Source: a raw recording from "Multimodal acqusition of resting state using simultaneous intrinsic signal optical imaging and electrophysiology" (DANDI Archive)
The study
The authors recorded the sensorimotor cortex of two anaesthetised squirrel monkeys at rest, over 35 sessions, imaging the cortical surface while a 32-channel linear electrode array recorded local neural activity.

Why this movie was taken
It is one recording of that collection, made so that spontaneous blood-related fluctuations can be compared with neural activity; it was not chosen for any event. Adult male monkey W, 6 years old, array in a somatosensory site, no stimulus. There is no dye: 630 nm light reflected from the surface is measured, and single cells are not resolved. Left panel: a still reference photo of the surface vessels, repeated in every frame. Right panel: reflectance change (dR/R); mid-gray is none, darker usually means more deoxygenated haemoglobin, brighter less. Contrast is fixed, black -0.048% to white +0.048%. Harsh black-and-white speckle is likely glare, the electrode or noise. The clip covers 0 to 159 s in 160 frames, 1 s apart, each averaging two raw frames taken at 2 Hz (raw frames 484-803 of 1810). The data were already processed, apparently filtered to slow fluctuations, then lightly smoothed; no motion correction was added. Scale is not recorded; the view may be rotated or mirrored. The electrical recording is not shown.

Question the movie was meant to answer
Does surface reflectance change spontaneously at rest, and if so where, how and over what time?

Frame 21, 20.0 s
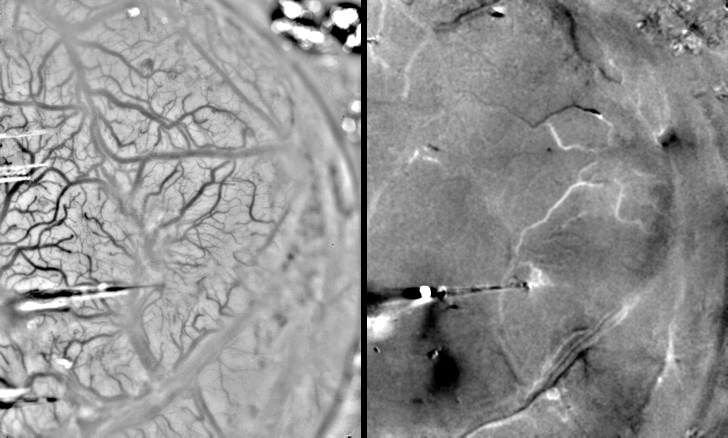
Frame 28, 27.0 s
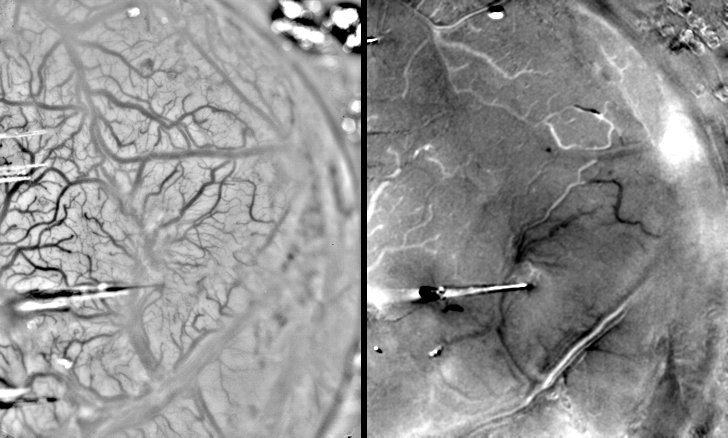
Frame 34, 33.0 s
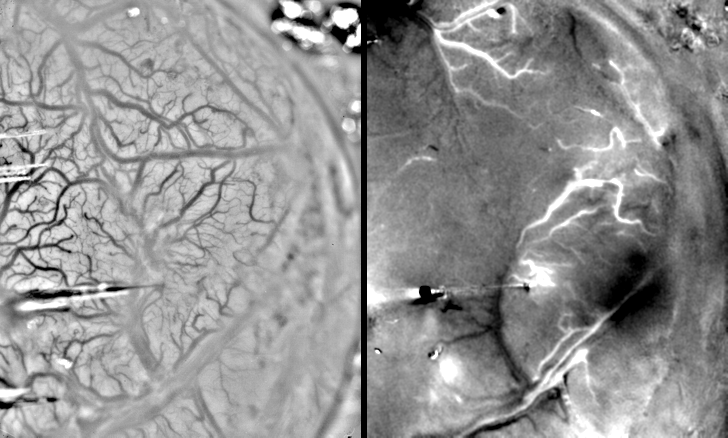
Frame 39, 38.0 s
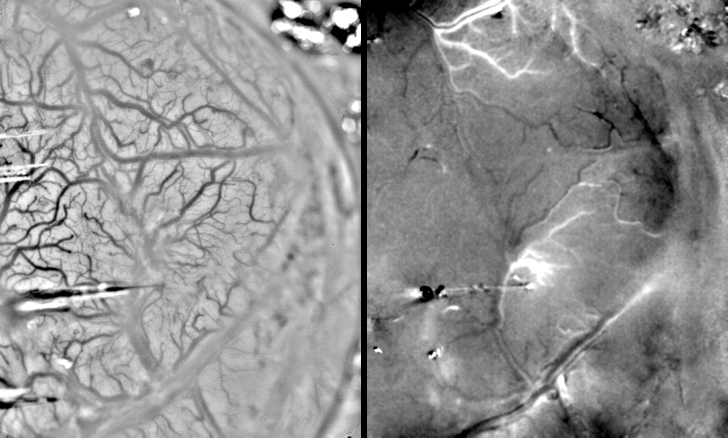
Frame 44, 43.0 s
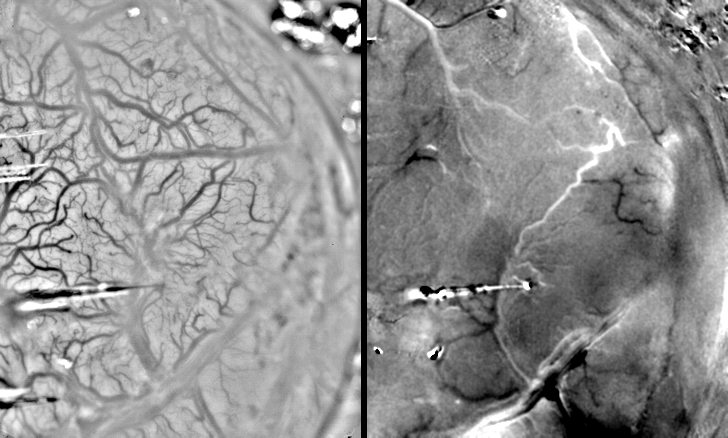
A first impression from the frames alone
A large, nearly silent vessel changes faintly along its whole length and may be an artery whose calibre swings precede vein swings. Seen: this vessel is among the clearest in the reference photo, yet it is almost absent from dR/R while the trunk and far tree beside it saturate. When it does appear, a long stretch has one sign at once: faintly dark at about 20-22 s, faintly bright at 127 s and again at 148-149 s. After the dark episode the nearby trunk and far-tree veins brighten (27-33 s). After 127 s the far-tree veins and trunk darken (131-133 s). At 148-149 s the bright line coincides with strong darkening of the trunk territory. Established: arterial blood is almost fully saturated, so at 630 nm an artery has little oxygenation contrast and would mainly show calibre, darker when wider. Inference: dark could mean dilation followed by fresher venous blood, and bright could mean constriction followed by deoxygenated venous blood. That would give an upstream driver for swings the notes leave undecided. Counter-evidence: the vessel also looks faintly bright around 138-140 s, while trunk veins are bright. Episodes are few and weak, and a large vein with well-mixed blood would also be quiet.

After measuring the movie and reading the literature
A quiet vessel flickers with a few others
In a resting monkey's cortex, one large vessel that looks silent does brighten and darken faintly along its length, in step with a few other vessels and mostly not with the strong veins nearby, so it may be an artery, but it does not reliably lead the vein changes.

First, what could not be tested: whether the vessel is an artery needs a second wavelength or dye, and whether it dilates needs a resolved width. Neither exists here. The test of its leading the veins was run and came out against the claim.

The brain surface is fed by arteries and drained by veins. At 630 nm, deoxygenated blood dominates, so veins swing strongly and arteries little (established). The first reader saw a broad vessel that hardly changes and suggested an artery whose calibre changes precede vein changes.

The faint changes are real. After subtracting the tissue beside it, the vessel's thirds rise and fall together (0.83); 1 of 1026 random copies did as well. The same vessel is coherent in both other recordings where it could be aligned. The far-tree vein swings about four times more. All three stated episodes hold, but they are 3 of 10 excursions. Brightness at 138-140 s, offered as counter-evidence, is mostly surrounding tissue.

Branches picked from a seed map co-vary with it here (0.50-0.76) while the far vein does not (0.11). Three of four repeat in recording 862, and none of five in blurred recording 880. Because I chose those branches after seeing the map, I repeated the test with vessel segments found automatically. Of 33 seen in both recordings, 3 follow the vessel in both (0.03 expected by chance, p = 0.0005). One plausibly joins it; two are distant, with no visible link. Eight of 33 other segments make equally repeatable seeds. So some vessels share this signal, but one connected tree is not shown. With the apparent crossing by a vessel carrying vein-like split streams, I put an artery at about 65%, a mixed vein at about 30%.

The driver claim is unsupported: in 0 of 3 recordings do veins consistently change in the opposite direction seconds later. The trunk moves the same way at zero lag. The upper vein is strongly opposite here (-0.65), but at zero lag and not in the other two. The authors' slow filtering makes swings flip sign before and after any event, so selected pairs look like cause and effect. The 160 s excerpt and frame averaging could equally hide a small lead.

Slow arterial oscillation distinct from venous deoxygenation is known in anaesthetised rats (PMC12715225) and mice (PMC12285523). The record is silent, and no source paper was found. What remains new is modest: a possible, unproven way to look for arterial signals in single-wavelength primate recordings. A green image and all 1810 frames would decide.

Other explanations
(a) Large well-mixed vein, about 30%. For: quiet; dark and broad in the photo; venous tributaries could co-vary too; the trunk moves in the same direction at zero lag (+0.56). Against: near-independence from the far vein (0.11) and apparent crossing by that vein. Not excluded.
(b) Artery driving the vein swings, about 7% as detectable here. For: upper vein -0.65 (p about 0.002, one of seven). Against: at zero lag, and -0.04, -0.06 in the other recordings; no lead in 3 of 3. Pooled topR vein at 8 s, p = 0.045, is one of nine uncorrected.
(c) Processing: the authors' filtering and any background subtraction could create opposite signs or ringing before and after an event; two-frame averaging and a 160 s excerpt hide sub-second and rare leads. It could not place a signal on a vessel outline, but could make the before/after pairs (likely) and some of the co-variation (about 10%).
(d) Motion or defocus, about 3%: one central peak, no two-edge reversal.
(e) Shielding of fluctuating tissue, about 3%: predicts a negative relation to flank; r = 0.00.
(f) Chance line, about 1%: 1 of 1026.
These overlap; (c) modifies rather than replaces an artery or vein.

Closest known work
Nearest: PMC12715225 (opened): anaesthetised rat, multi-wavelength imaging with electrodes; vasomotion near 0.1 Hz driven by the arterial tree, simultaneous along the MCA or a travelling wave (proximal leads by 0.95 s); total haemoglobin follows arteries, deoxyhaemoglobin draining veins. Same: slow spontaneous vessel signal at rest, apart from veins. Differs: known artery identity, species, frequency (here mostly 0.01-0.09 Hz), wavelengths. What is left as new: only the suggestion that single-wavelength 630 nm primate recordings contain such a weak quiet-vessel signal.
PMC12285523 (passages opened): arterial oscillations 0.06-0.2 Hz in anaesthetised mice.
PMC11931294 (passages opened): artery, vein and draining-vein responses to locomotion in awake mice.
PMC10622145 (passages opened): macaque motor cortex at 630 nm; early darkening of major vessels, vessel pixels excluded from analysis; no artery/vein separation in the passages read.

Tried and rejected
Lead over veins with phase-randomised surrogates: none consistent; an isolated tissue p = 0.002 at -25 s lag sat at the search edge and was dropped. Shielding rejected. Motion rejected. Travel direction: right end, left continuation and west branch peak 1.0-1.4 s before the middle, fitting no single direction at 1 s sampling. Calibre from profile width inconclusive. Transverse asymmetry 1.04 against 0.83-1.18 in veins: does not discriminate. Connected tree: not shown, since 2 of 3 unselected repeat segments are unconnected. Not run: electrical recording, all 1810 frames, second wavelength or dye.

